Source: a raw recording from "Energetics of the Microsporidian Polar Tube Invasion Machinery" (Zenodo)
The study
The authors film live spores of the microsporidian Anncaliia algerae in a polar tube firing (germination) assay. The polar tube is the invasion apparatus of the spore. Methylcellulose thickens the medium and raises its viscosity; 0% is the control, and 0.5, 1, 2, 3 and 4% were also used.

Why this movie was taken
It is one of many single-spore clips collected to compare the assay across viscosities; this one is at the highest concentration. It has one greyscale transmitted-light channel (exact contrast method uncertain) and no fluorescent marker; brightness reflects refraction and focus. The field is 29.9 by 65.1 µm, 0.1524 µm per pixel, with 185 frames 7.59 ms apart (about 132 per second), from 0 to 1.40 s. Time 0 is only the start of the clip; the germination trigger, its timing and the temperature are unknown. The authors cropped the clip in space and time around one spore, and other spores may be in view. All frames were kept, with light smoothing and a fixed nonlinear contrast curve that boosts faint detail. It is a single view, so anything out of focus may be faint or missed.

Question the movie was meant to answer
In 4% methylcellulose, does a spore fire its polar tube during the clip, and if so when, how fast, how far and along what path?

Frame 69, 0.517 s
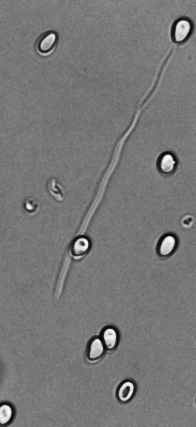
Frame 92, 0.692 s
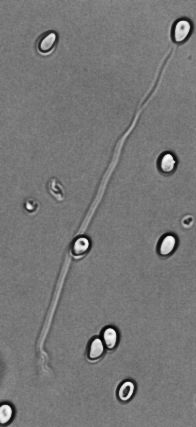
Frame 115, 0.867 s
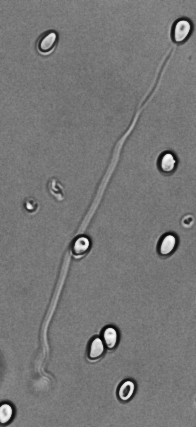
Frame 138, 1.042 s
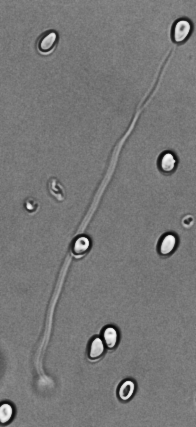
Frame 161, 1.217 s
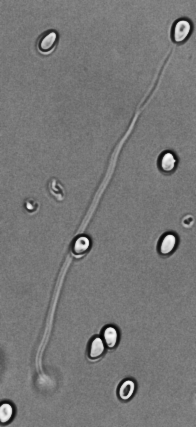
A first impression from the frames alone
Kinked distal tube straightens in sequence toward its end after the tip has almost stopped. Frames show: at 0.715-0.753 s the late tube has a sharp corner and then a zig-zag. The corner opens first (about 0.75-0.84 s). The terminal hook persists to 0.875 s and is gone by about 0.93 s. By 0.96-1.07 s the segment is one smooth bend, and its wall has shifted sideways by up to about 1 µm. The shaft nearer the spore holds still. Inference: the proximal-to-distal order suggests a pressure, fluid or cargo front moving down a soft, partly collapsed tube and stiffening it. Whole-segment elastic relaxation should not need that order. It may be a visible mechanical event between the end of extension and sporoplasm exit. Tilt into depth could mimic part of it.

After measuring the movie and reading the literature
Kinked tube end smooths out after firing
In one clip, a microsporidian spore's fired invasion tube had a zig-zag far end that smoothed into one gentle bend over about a quarter of a second, with movement spreading back toward the spore as well as toward the tip, and why it did so is untested.

The cause of this event was not established. The test for a front moving to the tip came out against it, and a simple test for elastic relaxation also failed.

When a microsporidian spore fires, a long thin tube shoots out and later delivers the cell contents. In this 4% methylcellulose clip the last few micrometres of the tube fold into a zig-zag as extension ends. Between about 0.78 and 1.0 s the folds smooth into one bend. This is one real event: drift is slow, no frames repeat, and focus is near steady until later.

The first reader saw proximal-to-distal straightening beside a still shaft. Row-by-row timing confirms one part: the corner changes before the hook in 4 of 4 choices of reference frames. The rest fails in all four: the limb between them changes after both, and the shaft just on the spore side is among the last to change. The shaft moves by 0.2-0.3 um, and the point of zero displacement creeps about 3 um toward the spore at about 17 um/s in 3 of 3 baselines.

Sharp folds first and long bends later suits an elastic thread relaxing in a viscous fluid. Against that, spread followed time with exponents of 0.45-1.03, not the 1/4 expected of free relaxation. The onset is uncertain and pushing may continue, so I keep this reading at only 40%.

A diffuse blob at the tip is growing by frames 95-100, before the corner opens. It may be early cargo or an out-of-focus coil. Where a droplet clearly emerges with a persisting crumple, the tube goes thin in 4 of 4 clips and the wavy shaft visibly straightens in 3. Here no abrupt thinning is seen by the end, although shaft contrast falls slowly.

Only 1 of 5 other clips, 3% Spore 3, smooths its kinks before a droplet is seen, and there the tip passes through an end-on view. In 4 of 5 the crumple largely persists, and in 4% Spore 7 it tightens. Smoothing is thus not a regular stage in these clips. A single focal plane means rotation in depth could produce much of it.

The source paper, in the passages I read, uses these clips for length and speed only. The nearest known result is PMC7526891: the A. algerae tube is wavy, loses waveform as cargo emerges, and ends in a hook. What is left as new is local timing detail from one event.

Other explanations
1. Cargo/droplet emergence or its tension straightens the end, about 25%. FOR: blob onset precedes corner opening; a defocused droplet looks similar in 4% Spore 3; in 4 of 4 opened clips of 1-4% with persisting crumples the tube goes thin as a droplet swells, with visible straightening of the shaft in 3 (4% Spores 3 and 7, 1% Spore 9); published loss of waveform at cargo emergence (PMC7526891). Shaft contrast falls from 59 (frame 140) to 50 (frame 170) before the main focus change, possibly early thinning. AGAINST: no abrupt thin, taut shaft by 1.4 s; terminal crumples persist during droplet growth in Spores 5 and 9. Cargo unlabelled.
2. Rotation or tilt in depth as main cause, about 22%. FOR: blob diffuse, tube image double; in 3% Spore 3 the tip becomes an end-on dot at frame 80, then swings into plane, and apparent contour runs 15.3 to 18.4 to 16.2 um. AGAINST: in-plane movement of 0.8 um here is real, but a rotating bend would also give that. One focal plane: cannot be excluded.
3. Proximal-to-distal pressure, fluid or cargo front, about 8%. FOR: corner before hook in 4 of 4 reference choices; roughly linear spread (but toward the spore). AGAINST: limb between is later than both, proximal shaft is among the last, node moves spore-ward in 3 of 3 baselines. Needs labelled cargo and two planes; not available.
4. Drift, refocus or splicing as sole cause: excluded. Remaining 5%: other.

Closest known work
Nearest: PMC7526891 (opened by passages). A. algerae PT is wavy as it emerges; waveform amplitude falls as cargo emerges, 'as has been previously noted' (their ref. 24); the fully extended distal end is curved and hooked; elongation, static phase, cargo emergence; A. algerae PT shortens 3%. Same: waviness, hook, smoothing late in firing. Left as new: only the local row-by-row timing of the distal zig-zag in one event, and that in 4 of 5 other clips it persists. PMC10942582 (opened by passages): source paper, kinematics only. PMC10931468 (opened by passages): V. necatrix triphasic firing and late shortening; no kink kinetics. PMC10468886 (opened by passages): J-shaped hook at A. algerae tip. PMC10381864 (opened by passages): calls the PT flexible. Frixione et al. 1992 is cited in these reviews and was not available.

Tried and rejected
Single-ridge centreline: good for y=300-340, fails in the kinks; its distal length and tortuosity numbers discarded. Run 27 failed half way on an unsupported argument; its main-movie numbers stand and the 3% trace was rerun; tips there were marked by eye. 3% tortuosity rises 1.04 to 1.51, then falls to 1.26: not simple straightening. Power-law test for elastic spread came out against the simple 1/4 law. Fluid-front reading tested by row timing and rejected. Contrast of the shaft as a thinning measure is confounded by focus after about frame 168. Artefact check: projection of a 3D bend could produce much of the apparent opening; the crop holds the whole visible tube end but one focal plane; 3-frame temporal smoothing (sigma 1 frame) and row averaging cannot create delays of 10-20 frames; fixed rows do not follow material points.

